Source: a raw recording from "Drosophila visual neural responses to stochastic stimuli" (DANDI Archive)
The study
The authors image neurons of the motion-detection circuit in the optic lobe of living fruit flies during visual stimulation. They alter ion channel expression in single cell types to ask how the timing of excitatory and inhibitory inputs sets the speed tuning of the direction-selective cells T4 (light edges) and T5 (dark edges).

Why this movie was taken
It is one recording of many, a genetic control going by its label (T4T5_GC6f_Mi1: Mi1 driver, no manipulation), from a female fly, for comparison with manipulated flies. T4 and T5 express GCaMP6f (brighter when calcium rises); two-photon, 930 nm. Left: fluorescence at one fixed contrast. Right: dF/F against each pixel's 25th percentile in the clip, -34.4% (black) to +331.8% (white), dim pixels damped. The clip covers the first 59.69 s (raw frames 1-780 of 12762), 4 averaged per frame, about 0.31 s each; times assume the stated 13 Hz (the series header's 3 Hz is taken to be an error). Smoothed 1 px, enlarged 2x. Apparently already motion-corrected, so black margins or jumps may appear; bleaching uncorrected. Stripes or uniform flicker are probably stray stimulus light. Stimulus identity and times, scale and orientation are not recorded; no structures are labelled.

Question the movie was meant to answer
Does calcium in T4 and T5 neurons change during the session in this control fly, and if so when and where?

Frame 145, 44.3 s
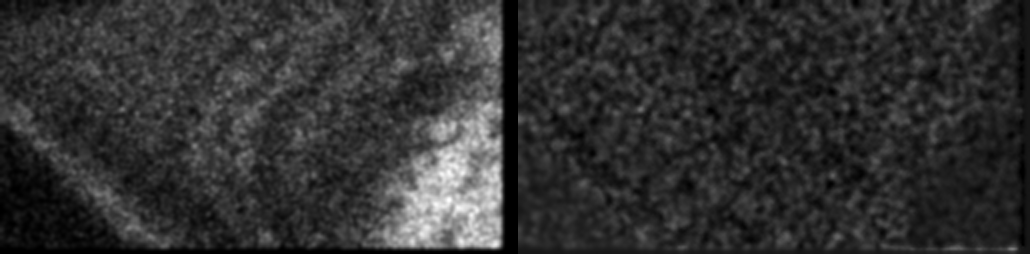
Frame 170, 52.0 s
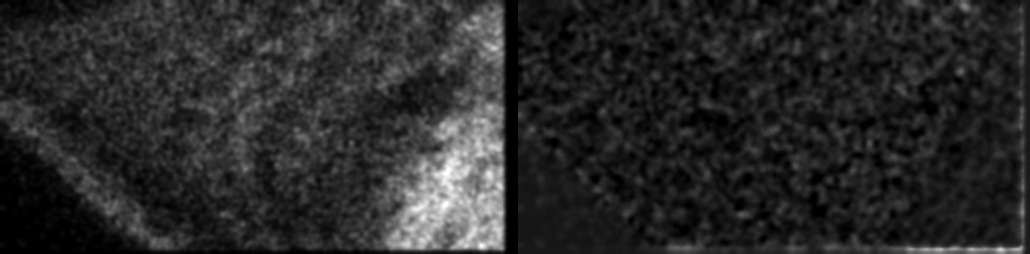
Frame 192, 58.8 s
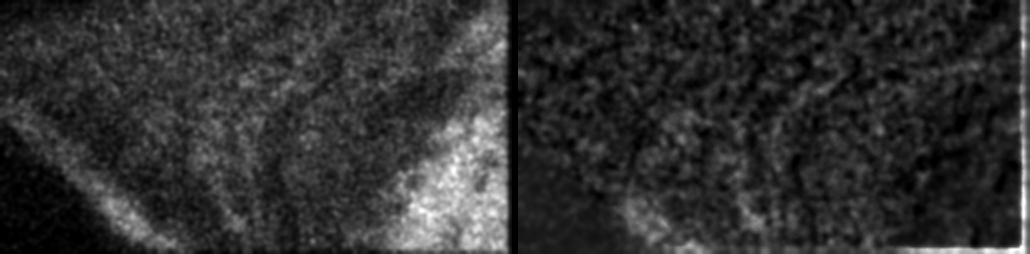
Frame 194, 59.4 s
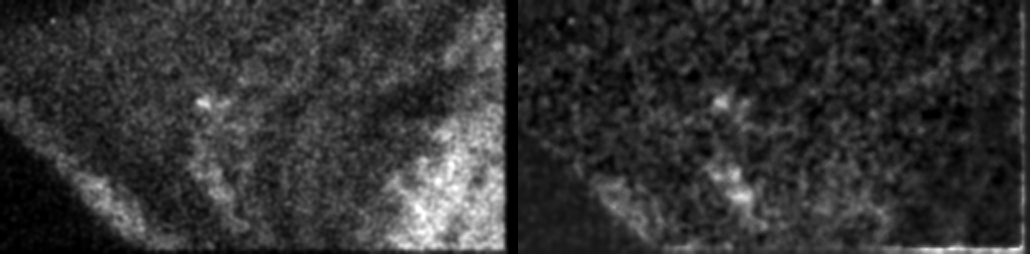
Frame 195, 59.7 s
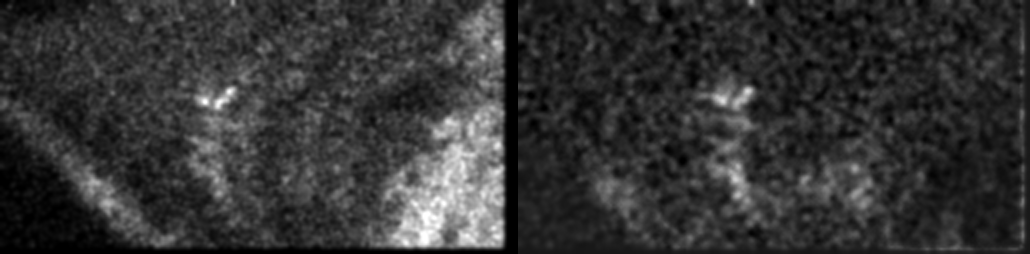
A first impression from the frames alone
The third sweep is compressed compared with the first, not an exact repeat. Frames and notes: in the first episode the band rises near 9.8 s and the upper cluster is bright by 11.7 s, after the band has largely faded. In the third the band rises near 58.2-58.5 s and the upper cluster is already bright at 59.4 s, together with the lower boutons and a still active band. The delay falls from about 1.9 s to about 0.9-1.2 s. Inference: a faster edge, a shifted path, or changed gain that brings the distal boutons above detection earlier. This matters because the study concerns speed tuning, and the notes treat this episode mainly as a repeat.

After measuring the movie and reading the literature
Third light sweep nearly repeats the first
When the screen brightened for the third time, this fly's motion-sensing cells lit up in the same order as the first time but about 0.4 seconds more tightly packed, and the clip cannot show whether the stimulus or the cells had changed.

The cause could not be tested: there is no stimulus log, the clip stops while the third sweep is rising, and the stray-light ramp is too noisy to give edge speed (factor 1.05, interval 0.5-1.45). What follows concerns one pair of sweeps in one fly.

T4 cells report moving light edges and are laid out as a map of visual space, so an edge should light successive sites in order. In this fly calcium sweeps ride on three rises of stray light and are almost absent on its two falls. The rise-and-fall cycle is clear in four of six movies and looks similar in the other two, where tissue contaminates the trace. This is not a general ON-only rule: other2, other3 and other6 do respond on falls. There is also brief activity near the top right at frames 181-187, before the third sweep.

The third sweep follows the first's order. Its delay from band to upper cluster is shorter by about 1.2-1.4 frames, 0.4 s (4.9 to 3.5 frames upper-left), less than the first reader stated. This holds under three background corrections at half-maximum, but at a lower threshold the upper-right interval includes zero. Cutting and scaling the first sweep does not create tightening. The band-to-lower delay does not change. Block-wise slopes, by contrast, are fragile: five of seven are below 1, and only one excludes 1. Averaging four raw frames limits timing to 0.31 s, so the effect is little more than one frame.

Higher gain is contradicted, since bouton amplitudes are 0.42-0.78 of the first. A faster edge remains possible (17%): one other fly tightens clearly and one leans that way, but one leans opposite and two are uninformative; the light shift also differs between flies, so comparing flies is a weak test. A different path fits modestly best (45%): sweep 2 runs backwards relative to sweep 1 in three of five flies including this one, but in other4 it does not. Ordinary variation of an identical stimulus holds 30%.

The nearest opened paper, PMC8769539, maps graded direction tuning in these terminals; only a small unexplained timing difference is left as new. The source paper could not be read. The deciding test is the stimulus log with frames after 780. Until then this is probably ordinary retinotopy, of low interest.

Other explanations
1. Exact repeat with ordinary trial-to-trial variation, or a small gaze or head shift (about 30%). For: light shift and most latencies agree within 1.5 frames; one pair per fly; direction of change is mixed across flies. Against: other4 tightens too; band duration and relative site amplitudes both change.
2. Faster third edge (about 17%, raised from 8%). For: robust region tightening here, robust slope below 1 in other4, a lean in other3. Against: other6 leans opposite; band to lower delay does not shorten; light ramp not measurably steeper. The cross-fly argument is weak, because the light shift itself differs (about 157 frames in main and other3, about 159 in other4 and other5), so the sequences may not be identical.
3. Higher gain (about 2%). Against: bouton amplitude is lower and tightening survives matched thresholds.
4. Artefact of truncation, threshold, motion or frame averaging (about 6%). Truncation control: a fake third sweep made from the first, scaled and cut, gives stretching or no change (-8.6 to +0.13 frames), never +1.2 to +1.4. Residual: 0.31 s sampling and threshold dependence at the upper-right site.

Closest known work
Nearest opened: PMC8769539 (passages read). Same: GCaMP6f in T4/T5 terminals, ON and OFF edges in eight directions, tuning varying gradually across the map, so one layer answers more than one direction. Differs: the passages read map tuning, not the delay between sites in two sweeps. Left as new: only a 0.4 s difference in one pair of sweeps, with no known stimulus.
PMC5047565 (passages read): diagonal gratings activate regions overlapping those of two cardinal directions. Differs: gratings and region size, not timing.
PMC5582866 (abstract only): T4 answer ON, T5 OFF, four cardinal subtypes. Differs: not sweep timing.

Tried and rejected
Mixed-tissue light trace suggested an early high part of the third ramp (shift 157.2 at 15%, 154.5-155 at 40-50% of plateau), dropped because the mask touched tissue near the active band. Pixel-wise ordinary regression rejected as biased by noise and truncation. Block total-least-squares slope in the main movie demoted after it proved setting-dependent. Its other6 'reversal' (interval above 1) is also demoted: clustered intervals exclude 1 in 1 of 9. Whole-trace shift fits mix duration with latency. Own-maximum thresholds rejected as inflated by the cut.

